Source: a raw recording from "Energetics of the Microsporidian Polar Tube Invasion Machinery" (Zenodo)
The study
The authors film live spores of the microsporidian Anncaliia algerae in a polar tube firing (germination) assay. The polar tube is the parasite's invasion apparatus. Methylcellulose thickens the medium; the conditions are 0% (control), 0.5, 1, 2, 3 and 4%.

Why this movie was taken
It is one of many single-spore clips, collected so that germination can be compared across media of different viscosity. One greyscale channel of transmitted light (exact contrast method uncertain); no fluorescent marker, so brightness reflects refraction and focus. Single panel, 67.1 µm wide by 32.5 µm high, 0.1524 µm per pixel, no scale bar or printed clock. 251 frames, 7.59 ms apart (about 132 per second), 0 to 1.90 s. Time 0 is only the clip start; the germination trigger, its timing and the temperature are unknown. The authors cropped the clip in space and time around one spore, so earlier and later events are missing, and other spores or their tubes may be in view. Frames were lightly smoothed and shown with a fixed nonlinear contrast curve that exaggerates faint detail. Anything out of the focal plane may be blurred or invisible.

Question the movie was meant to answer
In 1% methylcellulose, does the spore fire its polar tube during the clip, and if so, when, how fast, how far and along what path?

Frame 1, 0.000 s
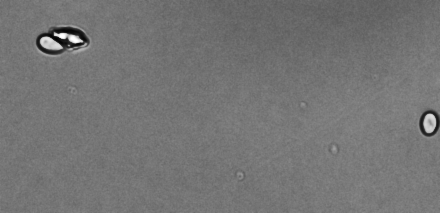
Microsporidian spores are dormant parasite cells built around a single-use injection device, and no spore here has visibly fired. In *Anncaliia algerae*, other work shows a rigid protein and chitin wall enclosing the infectious sporoplasm, a posterior vacuole and a long polar tube coiled beneath the wall and anchored at the apical end. Germination is thought to raise internal pressure, probably by osmotic water entry, until the tube bursts through the thin apical wall. It lengthens by turning inside out, so new tube emerges at the tip, and then carries the sporoplasm toward a host cell, all typically within about a second or two. Methylcellulose adds viscous drag outside the spore, so the experiment asks whether that load changes firing speed or tube length, and which resistances dominate the energy cost.

Two smooth oval spores, each about 4 by 3 µm, still have bright, refractile interiors, as expected of intact spores with dense contents. One presses against a larger, angular refractile body that could be debris or an abnormal spore. No filament leaves either spore, although a tube outside the focal plane would be missed. Stored coils cannot be resolved, and this frame cannot show whether pressure is already building.

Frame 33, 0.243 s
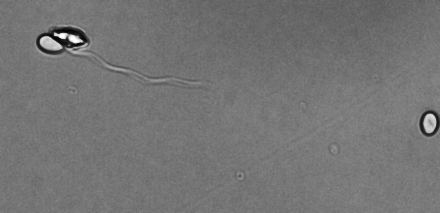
The spore beside the angular body has germinated and is firing its polar tube. A short stub appears at their junction between 0.122 and 0.160 s, reaches about 14 µm by 0.205 s and at least 23 µm by 0.243 s. The tip thus advances at roughly 250 µm/s with no obvious slowing, so 1% methylcellulose has not stalled this firing. The tube probably comes from the oval spore's tapered end, although the angular body could also be the source.

The bends nearest the spore stay almost in place while new length appears beyond them. That fits eversion at the tip, where the laid-down tube need not slide through the viscous medium. The tip fades into the background and may be leaving focus, making the lengths minimal.

The oval spore keeps its size and bright interior, so no bulk sporoplasm exit is evident; internal pressure probably drives extension, but cannot be seen. The distant spore remains unfired.

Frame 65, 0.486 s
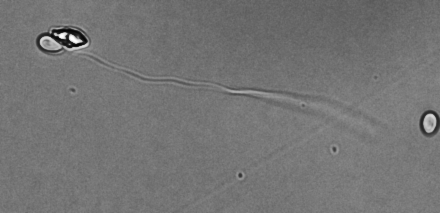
The polar tube keeps everting, but its visible advance slows sharply. The tip still runs at about 250 µm/s until 0.281 s, falls to roughly 110 µm/s by 0.365 s, then 50 to 80 µm/s, leaving about 50 µm exposed. Falling spore pressure and rising friction along the lengthening tube could both explain this, but the farthest stretch spreads into two faint, diverging edges as it leaves focus. A tilting tube would look shorter, so the true slowdown may be smaller.

The distal segment swings to a new heading between 0.281 and 0.327 s, and the waves near the spore flatten by about 0.365 s. The basal tube then barely moves while length is added distally, so tip eversion still fits, although the newly laid tube is flexible and can shift.

The firing spore darkens inside much more than the unfired distant spore, even though a field-wide focus shift touches both. Its contents are therefore probably rearranging or starting to leave, as expected if sporoplasm enters the tube once about half of it is out [PMC10381864]. A methylcellulose-free control clip supports this: the firing spore darkens while its unfired neighbour does not. No cargo is visible in the tube itself.

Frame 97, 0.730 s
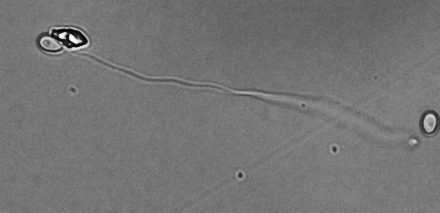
The polar tube is still everting, slowly, and its tip turns aside on reaching the distant spore. Eversion adds about 5 to 6 µm in this interval, at roughly 30 to 50 µm/s early on and slower toward 0.646 s, bringing exposed length to about 56 µm. The earlier waves hold their positions, so growth remains distal.

The blurred tip comes up to the distant spore's rim by about 0.67 s, becomes sharp and irregular at about 0.68 s, and by 0.730 s is a compact bright body about 1 µm wide, moved about 2 µm sideways and slightly back. The growing tip has most likely bent through the focal plane, so that the tube is seen partly end-on. Sporoplasm release is unlikely: in other clips of this study it makes a round droplet 2 to 3 µm across, and the tube behind it turns thin and faint at once, which does not happen here. The distant spore does not shift as the tip arrives, so a push against it is unproven.

The basal tube reads more as a single dark line, and the firing spore's interior goes on darkening. Focus contributes, since the unfired spore's rim changes too, but the larger loss in the firing spore fits contents entering the tube.

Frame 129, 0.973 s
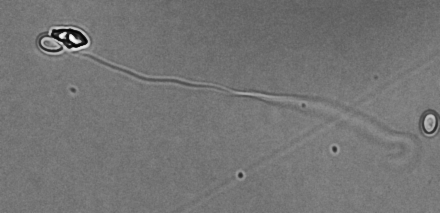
The polar tube's tip keeps everting and curls away from the distant spore into a hook about 3 µm wide, adding roughly 6 µm of visible path beyond the still-stationary shaft. The refractile tip moves about 60 µm/s until 0.768 s, slows to about 30 µm/s by 0.813 s, and after 0.851 s the end of the hook creeps on at only several micrometres per second. This fits late eversion at low residual driving pressure, with a flexible tip bending as it is laid down, although an out-of-focus segment swinging into view could add apparent length. About 62 µm is exposed by 0.973 s.

The bright tip body travels round the same arc that the hook then occupies, and fades into the tube's track. That identifies it as the advancing tip passing through focus, rather than released sporoplasm; no droplet accumulates and the shaft does not thin. *A. algerae* tubes are known to end in a J-shaped hook [PMC10468886], so this bend may be a normal feature of the distal tube.

The firing spore stays greyer inside than the unfired distant spore, consistent with contents having entered the tube. Both rims thin by 0.973 s as focus changes.

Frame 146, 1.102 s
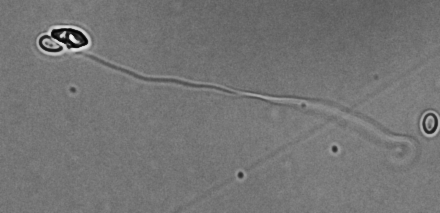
The polar tube has almost stopped extending, and no cargo leaves it. The shaft and its bends hold their positions, while the inner end of the hook appears to curl on by about 0.5 µm, leaving roughly 62 µm exposed after about 0.95 s of firing. A focus change in the same interval makes the hook clearer, so part of this small advance may be apparent. Residual pressure may barely exceed the tube's friction and bending resistance, or the last of the tube may be turning out.

In other work elongation is followed by a static phase in which most sporoplasm passes through the tube, before it emerges at the tip [PMC10381864]. This spore seems to be entering that phase. No bulge moves along the shaft, but cargo that fills the tube evenly would show none. The tube also does not spring back: in other work it shortens after the sporoplasm has left [PMC10931468], so its unchanged length suggests a tube that is still loaded.

The firing spore's rim thickens and dark specks appear inside. The unfired distant spore changes at the same moment, and the sharpest part of the tube shifts distally, so focus explains this.

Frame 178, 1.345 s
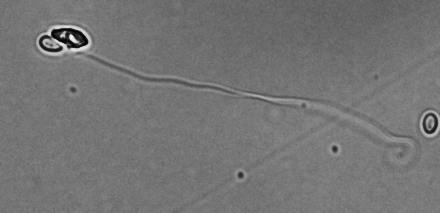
The fired polar tube rests along its shaft, but its tip is still creeping. The inner end of the hook curls on by about 0.9 µm over this interval, at roughly 4 µm/s, while focus on the tube and neighbouring spore holds steady. This slow, late growth probably means that a little pressure is still turning out the last of the tube, and brings exposed length to about 63 µm. Part of the gain could instead be a short segment of the tip tilting into focus.

Shaft and bends do not move, so the added length again appears at the tip. Other clips in 1% methylcellulose show the same slow distal creep before sporoplasm release. The hook neither straightens nor recoils.

No droplet forms at the hook, and the shaft keeps its full thickness and contrast. In those other clips release makes a droplet 2 to 3 µm across and leaves the tube abruptly thin and faint, so the sporoplasm has most likely not left here. It is probably still inside the tube and spore. The firing spore keeps its oval outline, which a rigid wall would hold in either case. The distant spore remains unfired.

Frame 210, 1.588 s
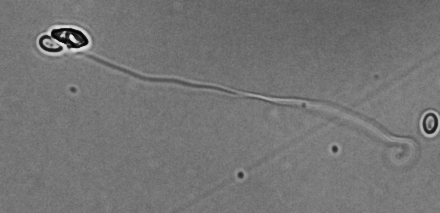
The fired polar tube is nearly at rest, with only a trace of tip growth and still no sporoplasm release. The shaft and bends hold position for another 0.24 s, and the hook's inner end advances by only about 0.3 µm, roughly 1 µm/s, so extension is dying away at about 63 to 64 µm. At this rate the growth is close to what can be resolved, and the frames cannot show whether the whole tube has turned out.

The hook persists without uncurling. Intrinsic curvature of the distal tube, attachment to the glass, or slow elastic relaxation in viscous medium could all hold it.

The shaft keeps the same thickness and contrast, no bulge travels along it and no droplet forms at the hook. Release in other clips of this study makes the tube thin and faint at once, so this tube is most likely still loaded and the spore remains in the static phase between firing and delivery. The firing spore's outline and internal specks stay the same, and the distant spore is still unfired.

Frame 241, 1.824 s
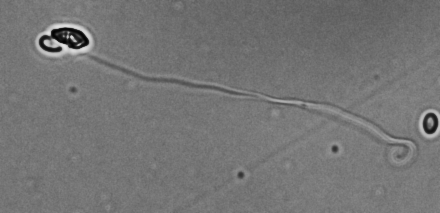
The fired polar tube stays loaded and nearly still, with no recoil and no sporoplasm release. Its bends and shaft hold their places while focus drifts: the hook's curl sharpens into a spiral, and the tube's sharpest stretch shifts several micrometres distally. Any further tip growth, at most about 0.3 µm, cannot be separated from this drift. A tube lying at a slight tilt would behave this way, so the visible length of about 64 µm is a projected length and probably a small underestimate.

No droplet forms and the shaft shows none of the abrupt thinning seen at release, although about 1.7 s has passed since the tube appeared. Three other spores filmed in 1% methylcellulose released their sporoplasm about 1.2 to 1.7 s after their tubes appeared, so this one is slow or has stalled, and one clip cannot tell which.

The firing spore's internal specks fade and its rim thickens, but the unfired distant spore's rim and interior change over the same period. The specks therefore depend on focus and are poor evidence about contents. The gap in the firing spore's rim faces the angular body, whose halo could hide the wall there, so it cannot be read as the exit pore.

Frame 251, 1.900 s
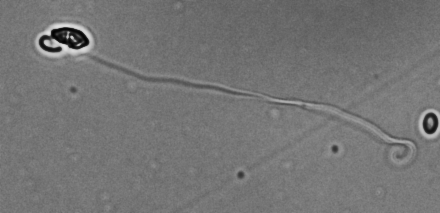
The fired polar tube holds its bends, shaft and hook to the end of the clip, with no recoil and no droplet. The sporoplasm has most likely not been released by 1.9 s, about 1.75 s after the tube appeared, because the shaft still lacks the thinning, fading and shortening that accompany release in other clips of this study.

Over the whole clip, the tube laid down about four fifths of its roughly 64 µm visible length in the first 0.35 s, peaking near 250 µm/s. It then slowed to a few micrometres per second after about 0.85 s and crept on at the hook for at least another 0.7 s. That profile fits a finite pressure store working against growing resistance, though pressure was never visible and one spore cannot show how much 1% methylcellulose contributed.

The shaft still points back to the junction where the oval spore meets the angular body, whose halo hides the exit. The oval spore is the probable source, and it alone darkened strongly inside as the tube grew. The distant spore never fired.

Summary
A microsporidian spore is a single-use injector: in other work, internal pressure drives a coiled tube out by eversion, sporoplasm passes through it during a static phase, and it emerges at the tip as the tube then shortens [PMC10381864, PMC10931468]. Here, two oval spores are intact and refractile at 0 s. The one beside an angular body probably fires between 0.122 and 0.160 s. Its tube reaches at least 23 µm by 0.243 s at about 250 µm/s, slows after 0.281 s, and shows about 50 µm by 0.486 s. Bends near the spore shift little while length is added distally, as tip eversion predicts. The firing spore darkens inside more than the unfired one, so contents are probably entering the tube. The tip reaches the distant spore's rim near 0.68 s, turns away and curls into a hook. After about 0.85 s only the hook's inner end creeps on, at a few micrometres per second or less, to roughly 64 µm. The slowing fits falling pressure, rising resistance or both. No droplet, tube thinning or recoil appears, so sporoplasm has most likely not been released by 1.9 s. The distant spore never fires.

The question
Yes, a spore fires in 1% methylcellulose; the movie answers clearly on firing and partly on speed, length and source. The tube is absent at 0 s and appears by 0.160 s. Its visible tip peaks near 250 µm/s to 0.281 s, falls to roughly 110 µm/s by 0.365 s, then slows to a few micrometres per second after about 0.85 s. The tube runs with gentle bends toward the distant spore, then hooks away (0.486 and 1.102 s). The same shaft at 1.588 and 1.900 s, with a slightly more tightly closed hook, gives a final projected length of roughly 64 µm. Distal blur makes intermediate lengths and speeds uncertain, and the angular body hides the exit. One clip cannot show methylcellulose's effect.

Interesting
1. The tube's last few micrometres form a lasting hook, laid down by a tip that first shows as a compact bright body. *A. algerae* tubes often end in a J-shaped hook [PMC10468886], so intrinsic curvature is plausible; weak late driving force, or contact with the distant spore that the tip had just reached, could also bend it. The hook is certain, its cause is not; compare many spores away from obstacles in three dimensions, and free hooked tips to see whether they uncurl.

2. The spore fires almost fully but does not visibly deliver. Three other spores in 1% methylcellulose released a droplet 2 to 3 µm across about 1.2 to 1.7 s after the tube appeared, with the tube abruptly thin and faint; this tube stays unchanged for about 1.75 s. Confidence that release did not occur in the clip is high, but whether it was delayed or blocked is open. Film for longer, and label sporoplasm membrane and nuclei to see where the cargo waits.

3. The new tube's early waves flatten by about 0.365 s and its distal segment swings, yet the shaft later holds its bends. The tube may be flexible under load and then stiffen as cargo fills it, or be held by surface contact or viscous medium. Confidence is moderate for early flexibility and low for stiffening; test by bending fired tubes with flow or optical tweezers before and after sporoplasm release.

